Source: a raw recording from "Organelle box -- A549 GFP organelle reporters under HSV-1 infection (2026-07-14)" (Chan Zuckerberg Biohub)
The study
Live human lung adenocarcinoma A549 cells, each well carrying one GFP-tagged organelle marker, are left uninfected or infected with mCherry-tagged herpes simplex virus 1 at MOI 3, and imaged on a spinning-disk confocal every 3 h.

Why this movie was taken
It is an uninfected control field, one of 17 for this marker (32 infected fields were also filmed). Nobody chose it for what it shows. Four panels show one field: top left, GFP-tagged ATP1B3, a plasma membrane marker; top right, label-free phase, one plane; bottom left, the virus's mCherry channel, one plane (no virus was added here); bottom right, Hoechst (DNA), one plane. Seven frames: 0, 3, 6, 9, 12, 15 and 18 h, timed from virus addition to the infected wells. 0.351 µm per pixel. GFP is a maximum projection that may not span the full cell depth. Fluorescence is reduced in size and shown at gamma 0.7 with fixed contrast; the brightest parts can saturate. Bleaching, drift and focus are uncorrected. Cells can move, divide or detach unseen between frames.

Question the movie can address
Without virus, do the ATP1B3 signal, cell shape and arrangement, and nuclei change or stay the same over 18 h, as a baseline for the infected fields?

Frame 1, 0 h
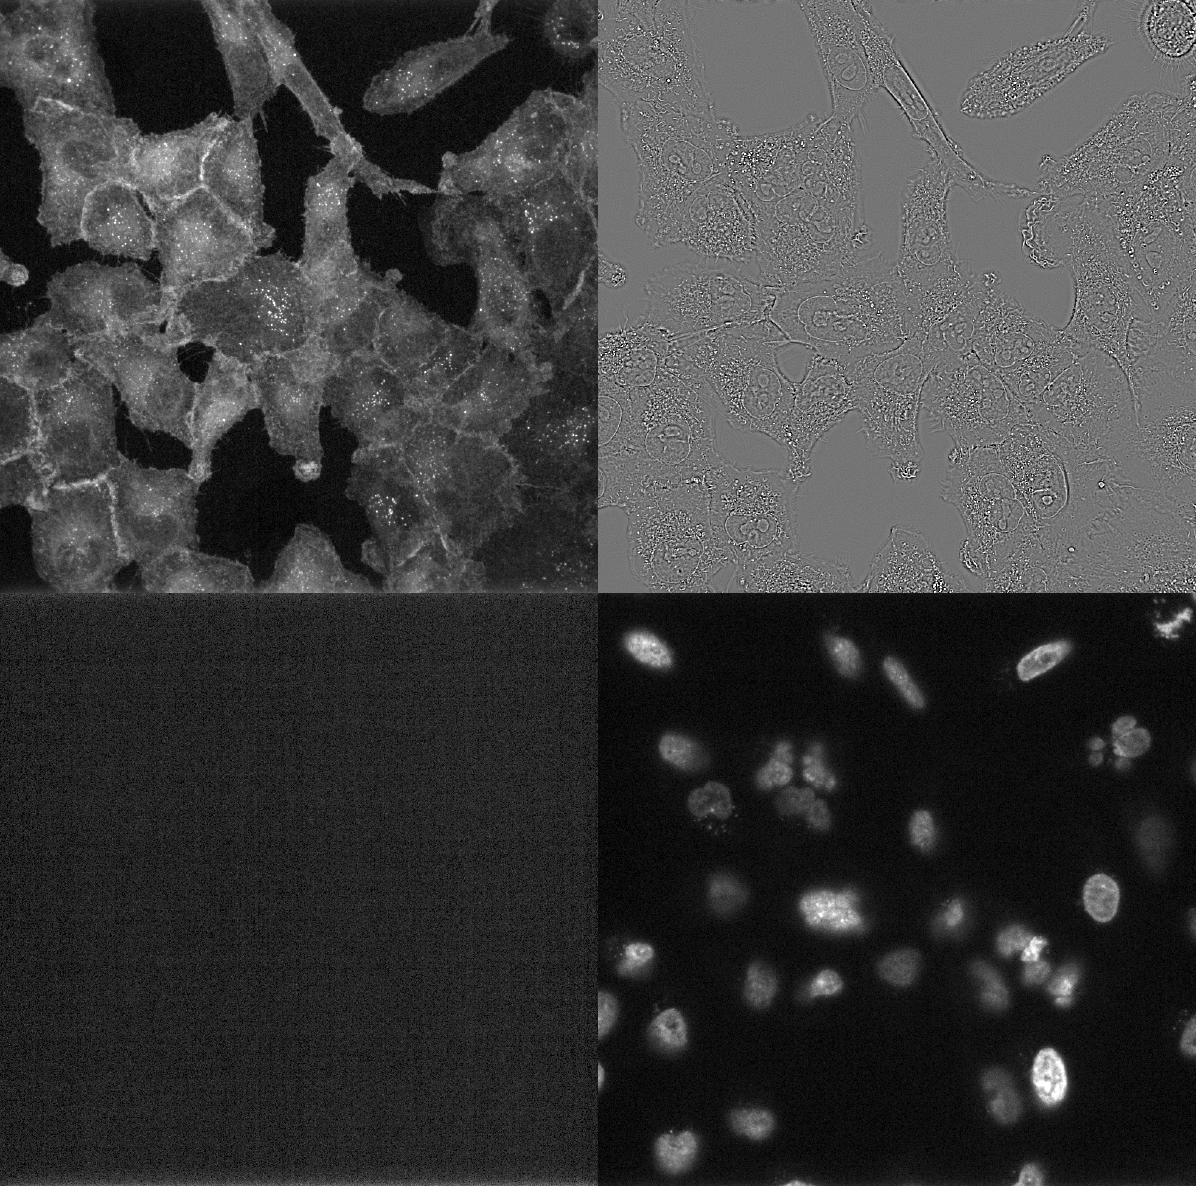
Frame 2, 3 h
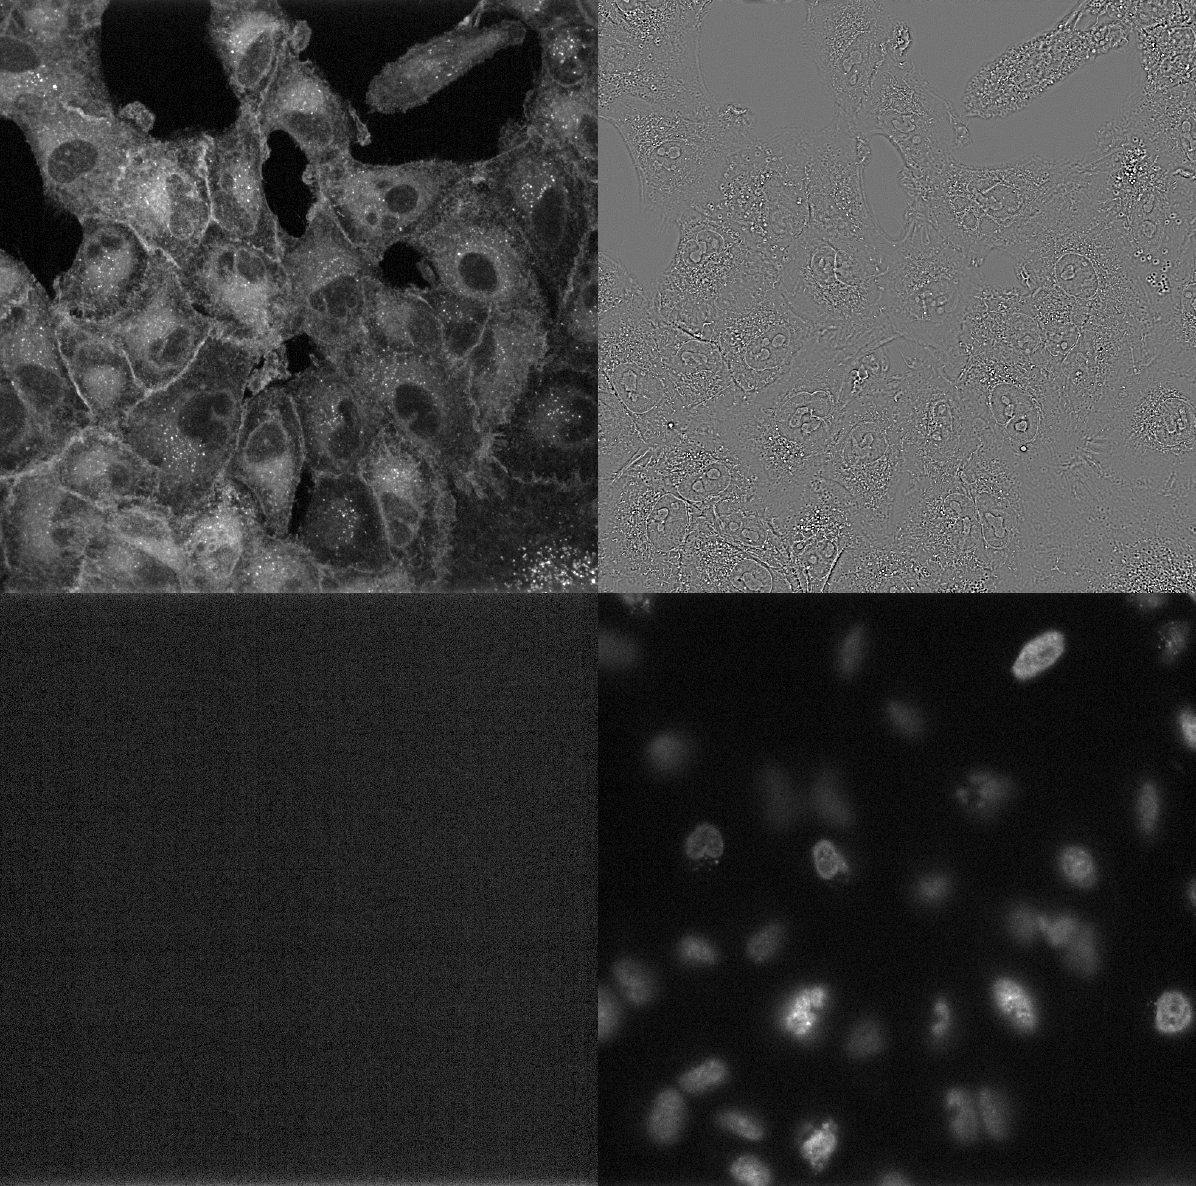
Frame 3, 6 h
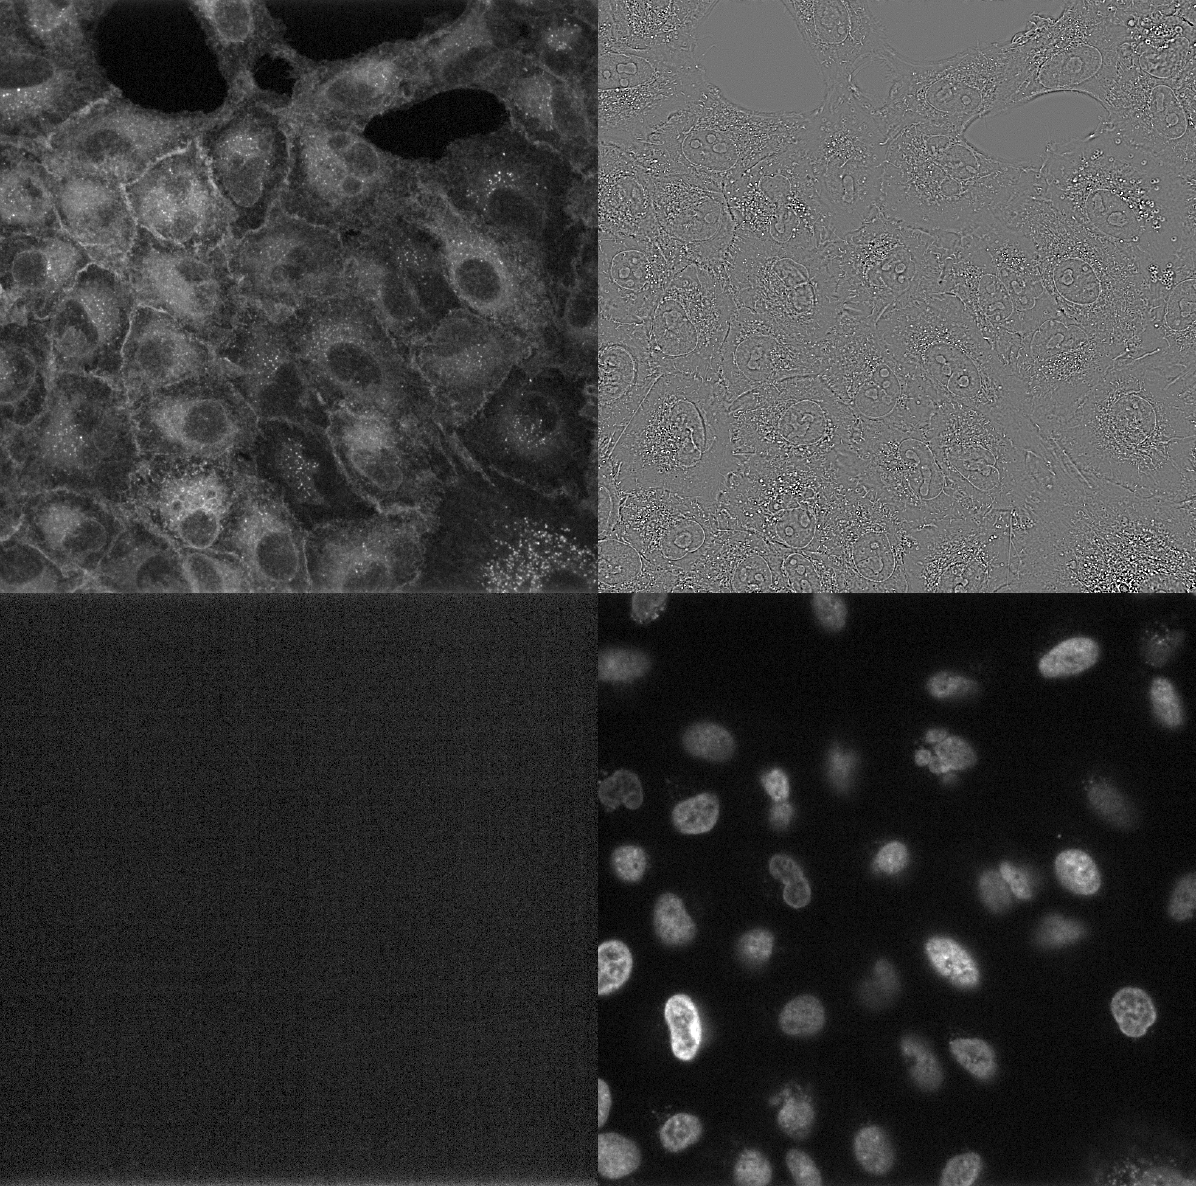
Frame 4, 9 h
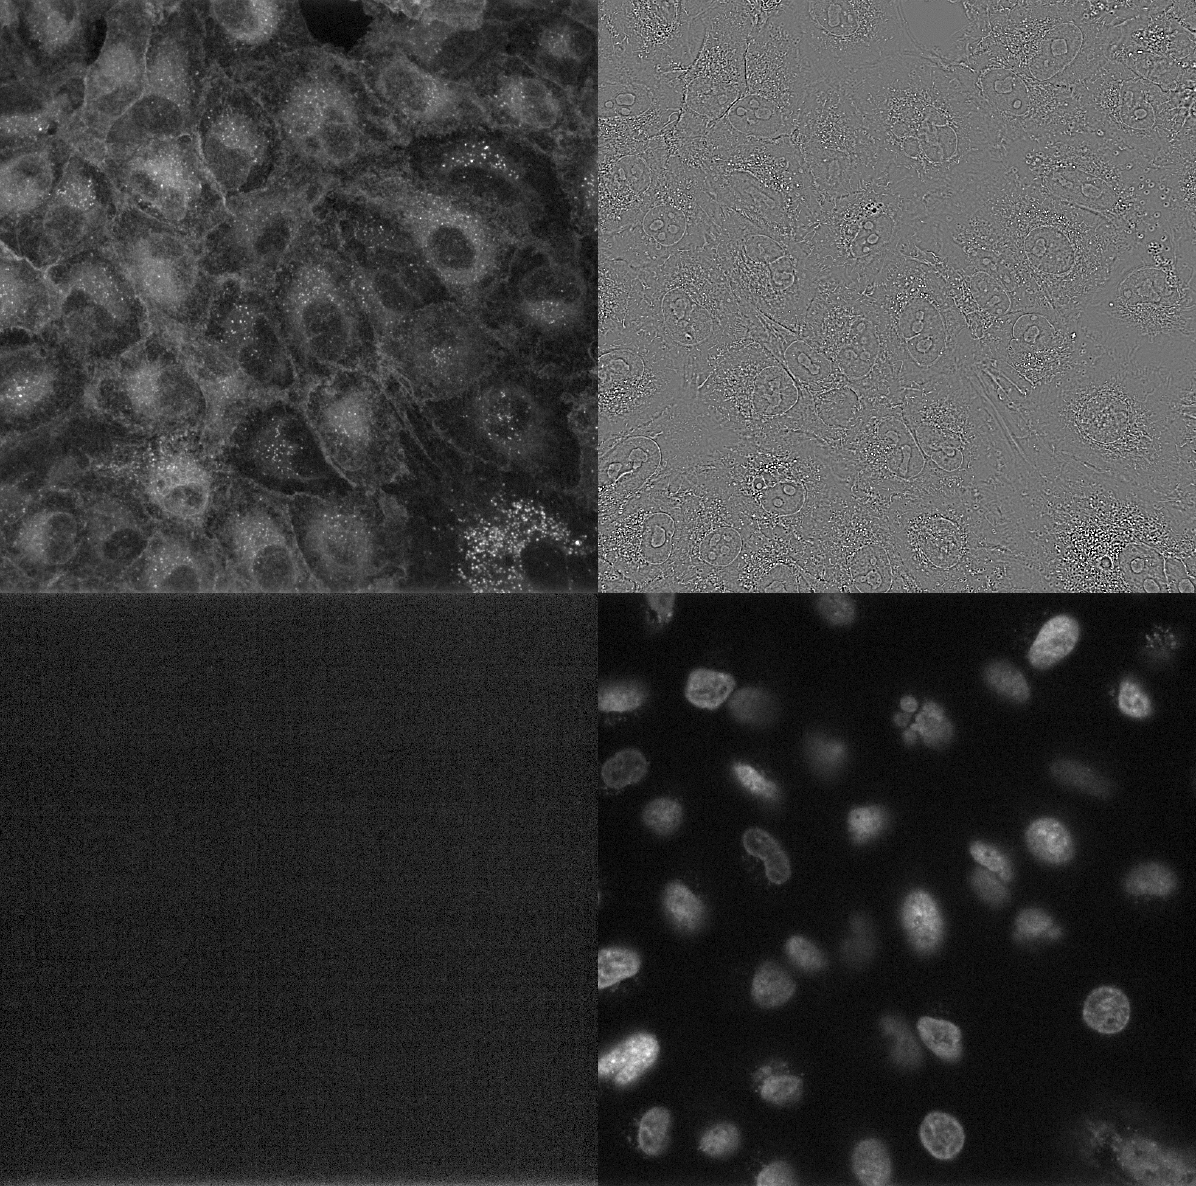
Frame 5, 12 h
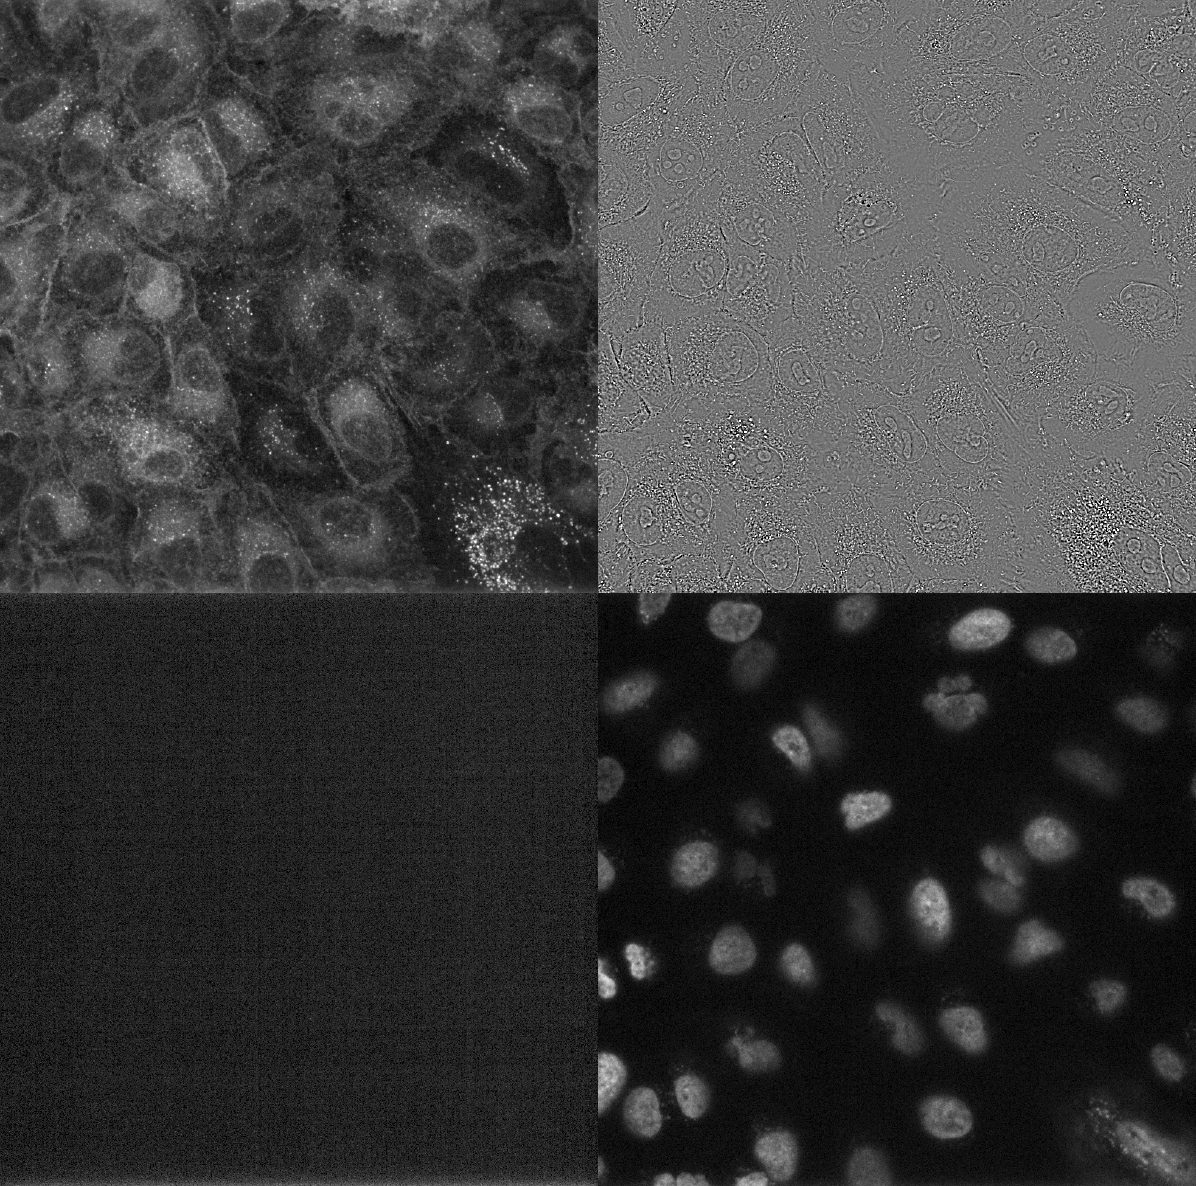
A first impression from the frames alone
Multilobed nucleus enters an apparent mitosis and is followed by two irregular nuclei and a small extra body. Seen: a cluster-of-lobes nucleus persists at 3-12 h, a rounded cell with compact chromatin occupies its place at 15 h, and two uneven nuclei with a small body lie there at 18 h. Inference: a lobed or multinucleate cell can pass mitotic entry, gather its chromosomes and pass on the irregularity. The alternative is failed cytokinesis, leaving one binucleate cell. An uninfected lineage like this matters because irregular nuclei could be scored as viral damage in infected wells.

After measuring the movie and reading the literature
A many-lobed nucleus still makes one mitotic plate
In an uninfected lung cancer culture, one cell whose nucleus was split into several lobes at 3–12 h was followed, in the same place, by a single mitotic chromosome plate at 15 h and two irregular nuclei at 18 h; whether the cell finished dividing, and whether its odd nuclear shape was inherited, cannot be told.

Three things cannot be claimed. The GFP boundary test did not show whether the 18 h pair are two cells. Shape measurements do not support inherited irregularity. The 'small extra body' is, in this plane, a lobe joined to the left nucleus.

What remains is one cell. Its nucleus consists of a large lobe and several small round ones in Hoechst at 6, 9 and 12 h and, less securely linked, at 0 h. At 3 h Hoechst is defocused, but GFP shows several nuclear holes in one cytoplasm and phase shows matching outlines, which argues against stacked cells. At 15 h a rounded cell with retraction fibres and a compact chromatin bar lies 8 px away; the next object is 81 px away and typical displacement is 20 px. At 18 h two decondensed nuclei lie there, with no other object within 90 px. The identity is close to secure despite the 3 h gaps.

The plate is 15.8 µm long, like nine others (14.6–16.5 µm). Its dim waist (0.43) is the lowest of ten but near the next value (0.54), so it is not clearly abnormal. Hoechst is one plane: chromosomes or lobes out of focus could be missed, so 'all DNA in one plate' and 'fewer lobes afterwards' are not shown.

After each nucleus is separated, the pair has solidity 0.92 and 0.84. Seven presumed daughters of oval mothers span 0.80–0.94, while seven oval mothers span 0.93–0.97. Irregular nuclei soon after mitosis are therefore ordinary here. The lobed mother's own solidity (0.83–0.87) overlaps too, so this measure cannot show repair either.

In the main movie and three controls, 1 of 9 traced mitoses had a many-lobed mother, and of 5 lobed or notched nuclei followed for 15–18 h only this one divided. None of five further movies repeated the sequence. Lobed nuclei are present in all four control fields, so a lobed outline alone is not evidence of viral damage; rim-like Hoechst with cleared interiors is the more distinctive late change in the two infected fields.

The record has no paper. The nearest work opened, PMC2851613, films micronucleated HeLa cells entering mitosis and giving daughters with none or more micronuclei; PMC9968706 quantifies persistence and reincorporation and includes untreated micronucleated cells. Left as new is a single A549 example: real, well located, ordinary in kind, and of limited interest.

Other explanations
1. Failed cytokinesis, one binucleate cell at 18 h: about 40%. For: nuclei touch, no membrane resolved. Against: oppositely placed GFP-bright zones. The boundary test failed to discriminate.
2. A different cell divided there: about 5%. For: 3 h gaps. Against: 8 px versus 81 px to the next object, and no lobed nucleus left over nearby.
3. The 18 h nuclei are unrelated neighbours: about 5%. Against: next object 90 px away.
4. Lobes are overlap of several cells, or a projection or focus artefact: about 3%. Hoechst and phase are single planes, so the lobes and plate are not made by maximum projection; GFP (a projection) independently shows the holes. Single-plane Hoechst COULD hide lobes or off-plate chromosomes above or below focus, so 'one plate holding everything' and 'fewer lobes afterwards' are open to this artefact.
5. Dying cell with condensed DNA: about 2%. Against: ordinary-length plate, then two decondensed nuclei.
6. Irregular shape at 18 h is ordinary early post-mitotic shape: about 60%, favoured by a check.
7. Dumbbell plate is an optical cut through a chromosome ring: inference, untested.

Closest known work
Nearest: PMC2851613 (opened), HeLa H2B-GFP in low hydroxyurea: micronuclei become hard to trace among condensing chromosomes at mitosis, and daughters have none or more (Fig. 7A, B by caption); 10 of 27 multinuclear cells reached another mitosis. Same event type, densely filmed. Left as new here: only an uninfected, drug-free A549 example with several lobes, at 3 h sampling.
PMC9968706 (opened): HeLa micronuclei persist 74.7–88.9% or reincorporate 10.8–24.3% per cycle; micronucleated untreated controls were included, so 'drug-free' is itself not new.
PMC7502055 (opened): same approach with etoposide; fewer micronuclei after mitosis scored as reincorporation.
PMC8035210 (opened in part): drug-induced multinucleation in RPE1 blocks S phase, unlike micronucleated or misshapen nuclei. No contradiction: lobed versus multinucleate is not resolved here.
PMC6051344, PMC10307639 (search extracts only): micronuclear chromosomes in the next mitosis.
PMC5378911, PMC6832731 (search extracts only): HSV-1 chromatin marginalization.

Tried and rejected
Correction made on recheck: the earlier solidity of 0.74 for the left 18 h nucleus measured the merged pair, and one oval mother there scored 0.71 because its bright rim broke the threshold; both were redone with filled objects. Even then the pair merges at 40–50% thresholds, so only 70% separates both nuclei.
GFP boundary profile at 18 h: run with same-cell and neighbour comparisons, did not discriminate.
Drift by phase correlation: uninformative in a moving monolayer; landmark nucleus and nearest-neighbour displacements used.
Integrated Hoechst (about 294, 232, 227 at 12, 15, 18 h): rejected as DNA content, being one plane with focus changes and gamma coding.
Automatic mitosis detection by brightness: returned many interphase nuclei, not used for counts.
Searches for spontaneous multilobed A549 nuclei followed through mitosis: no direct match.

